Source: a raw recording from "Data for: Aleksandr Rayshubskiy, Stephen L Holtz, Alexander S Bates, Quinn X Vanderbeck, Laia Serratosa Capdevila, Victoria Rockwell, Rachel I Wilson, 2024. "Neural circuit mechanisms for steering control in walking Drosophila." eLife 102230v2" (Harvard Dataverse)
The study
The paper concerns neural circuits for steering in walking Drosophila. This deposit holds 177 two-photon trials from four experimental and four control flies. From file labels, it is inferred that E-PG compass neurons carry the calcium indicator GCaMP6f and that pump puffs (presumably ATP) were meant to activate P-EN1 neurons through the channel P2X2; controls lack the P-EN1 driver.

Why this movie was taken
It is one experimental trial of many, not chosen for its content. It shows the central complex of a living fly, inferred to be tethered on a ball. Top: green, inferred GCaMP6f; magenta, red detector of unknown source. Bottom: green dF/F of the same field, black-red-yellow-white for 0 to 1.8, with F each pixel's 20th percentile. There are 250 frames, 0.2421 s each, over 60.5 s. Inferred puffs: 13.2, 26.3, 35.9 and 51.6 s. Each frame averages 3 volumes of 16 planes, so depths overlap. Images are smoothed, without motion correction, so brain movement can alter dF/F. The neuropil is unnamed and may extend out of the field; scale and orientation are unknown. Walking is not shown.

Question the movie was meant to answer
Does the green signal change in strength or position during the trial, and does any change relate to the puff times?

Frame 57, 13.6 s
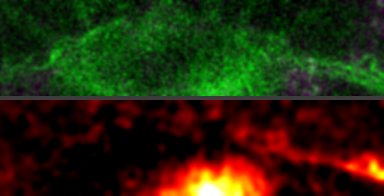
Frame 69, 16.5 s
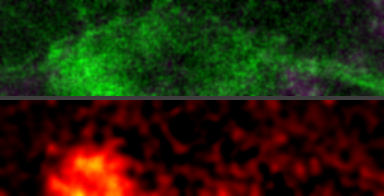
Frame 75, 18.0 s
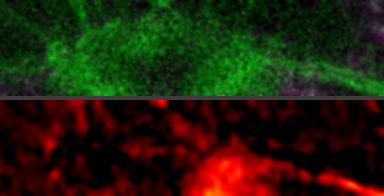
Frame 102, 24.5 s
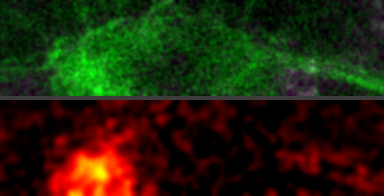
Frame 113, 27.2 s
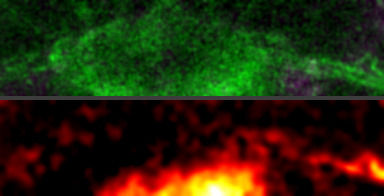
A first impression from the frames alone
A forked outer branch of the strand lights up early after puffs, while other strand-side activity lights a single line. Seen: at 13.6, 27.2, 27.5 and 52.5 s the strand's outer end shows a fork or hooked second branch in dF/F, faintly also in raw GCaMP6f. At 20.7 and 53.5 s the E-PG bump sits higher on the strand side and the strand brightens mainly as a single line. The notes treat the outer end as one structure. Inference: the strand may bundle neurites of different cells, with the second branch belonging to those whose sector is the lowest arc. If so, it gives a readout of activity that the field crops. A P-EN1-related response in fine processes, or ATP reaching those processes, would be a different explanation. At 36.2 s the fork is not clear, so it may depend on exact bump position or depth.

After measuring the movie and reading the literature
A hooked side fibre follows one compass direction
In one fly, a cable leaving the brain's compass ring shows separate fine lines, and a hooked one is brightest when compass activity sits at the bottom of the visible ring, mostly just after a drug puff and more weakly without one.

What could not be tested comes first. The fibre was not traced, the unaveraged planes were not available, the control fly shows no matching branch, and every usable recording is from one fly. Cell type, destination and cause are therefore inferred.

The fork is real. A sharply outlined hooked fibre leaves the outer end of the strand, visible in raw fluorescence and in mean and SD images. Its dF/F rose from about 0.3 to 3.7-4.9 after 4 of 4 puffs, including the third, where the reader thought it unclear, and all 25 of its brightest frames follow puffs and are undisplaced. Other bright single-line frames (12, 24-25, 159) are brain motion.

The hook depends on bump position. In 4 of 4 usable trials of this fly it correlates best with the lowest arc (x 175-185), and the upper line with the right side (x 235-265). In trial 22 a lower line follows the left side. The order survives removal of puff windows in 3 of 3 trials and appears in the trial with no puffs. During the last puff response the bump slid right: the hook fell to 0.5-0.7 as the upper line rose to 2.1. This fits E-PG neurites from different wedges sharing a strand, perhaps towards the gall.

Position may not be everything. A model fitted without puff frames predicts the shape of the post-puff hook signal (r about 0.9) but too little of it in 3 of 3 trials, and the hook's slope on the lowest arc is steeper after puffs in all three. Only 6 of 16 brief non-puff visits to the lowest arc lit the hook clearly, and strong non-puff bumps nearby gave 0.5 in 3 frames against 2.6 after puffs. The bump's centre may lie below the field after puffs, or calcium may rise nonlinearly, or the puff may add drive. I cannot separate these.

Averaging over 3 volumes of 16 planes could overlay fibres from different depths, so 'branch' may be two crossing fibres. It would not by itself create different position tuning, though a slight focus change after puffs, hinted at by static structures (0.664 against 0.688), could alter amplitudes.

The source paper reports the bump jump and sector dF/F; the passages read do not mention the strand. The nearest opened result is E-PG gall calcium during P-EN activation in dissected brains (PMC5440168), and the anatomy is known (PMC9477501). What remains new is line-by-line tuning within the strand of one living fly: modest, and largely expected from the wiring.

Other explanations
1. Puff adds something beyond bump position (P-EN1 drive, recruitment of extra cells, or direct ATP), alone or on top of tuning: about 20%; as the whole explanation about 7%. For: larger post-puff gain in 3 of 3 puff trials and weak non-puff events. Against as the whole: same tuning order without puffs, and the hook falls while puff-evoked activity continues once the bump moves right; the sensor is under 60D05-LexA and ATP dye was bridge-confined in the paper. Timing does not decide: over 15 puffs the hook peaked before the lowest arc in 6, with it in 5, after it in 4.
2. Motion or focus: under 5%. The small post-puff drop in static-structure match fits a slight depth change, but displaced frames look different and lose the hook.
3. A non-E-PG cell in 60D05-LexA that shares heading tuning: about 5%, not excluded.

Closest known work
Nearest: PMC5440168 (passages opened). Same: E-PG cells link single wedges to bridge and gall, and E-PG gall calcium was imaged while P-ENs were activated. Differs: dissected brain, averaged gall response, no bump position or fibre tuning; it says gall arbors show no stereotyped pattern. PMC9477501 (passages opened): each E-PG connects one wedge to one glomerulus and innervates the gall, wedges alternating left and right; EM only, predicts fibres of many sectors in one strand. PMC12279373 (passages opened): same experiment, strand not analysed. PMC6283239 (passages opened, read cut short): gall naming and anatomy. What is left as new: line-by-line tuning inside the lateral strand of one living fly.

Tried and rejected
Trial 11 as no-puff test: streaks only. Control fly04: no matching branch. My first draft said a puff-specific gain was not needed, from one matched bin (1.06, n=4, against 0.86, n=33); the full test shows larger post-puff gain in 3 of 3 trials, so that claim is withdrawn. My draft used early peaking in 3 of 4 puffs; over 15 puffs it is 6 of 15, so it is dropped. Frames 12, 24-25 and 159 as activity: rejected, displaced. Literature searches for in vivo E-PG gall or axon imaging found no match.

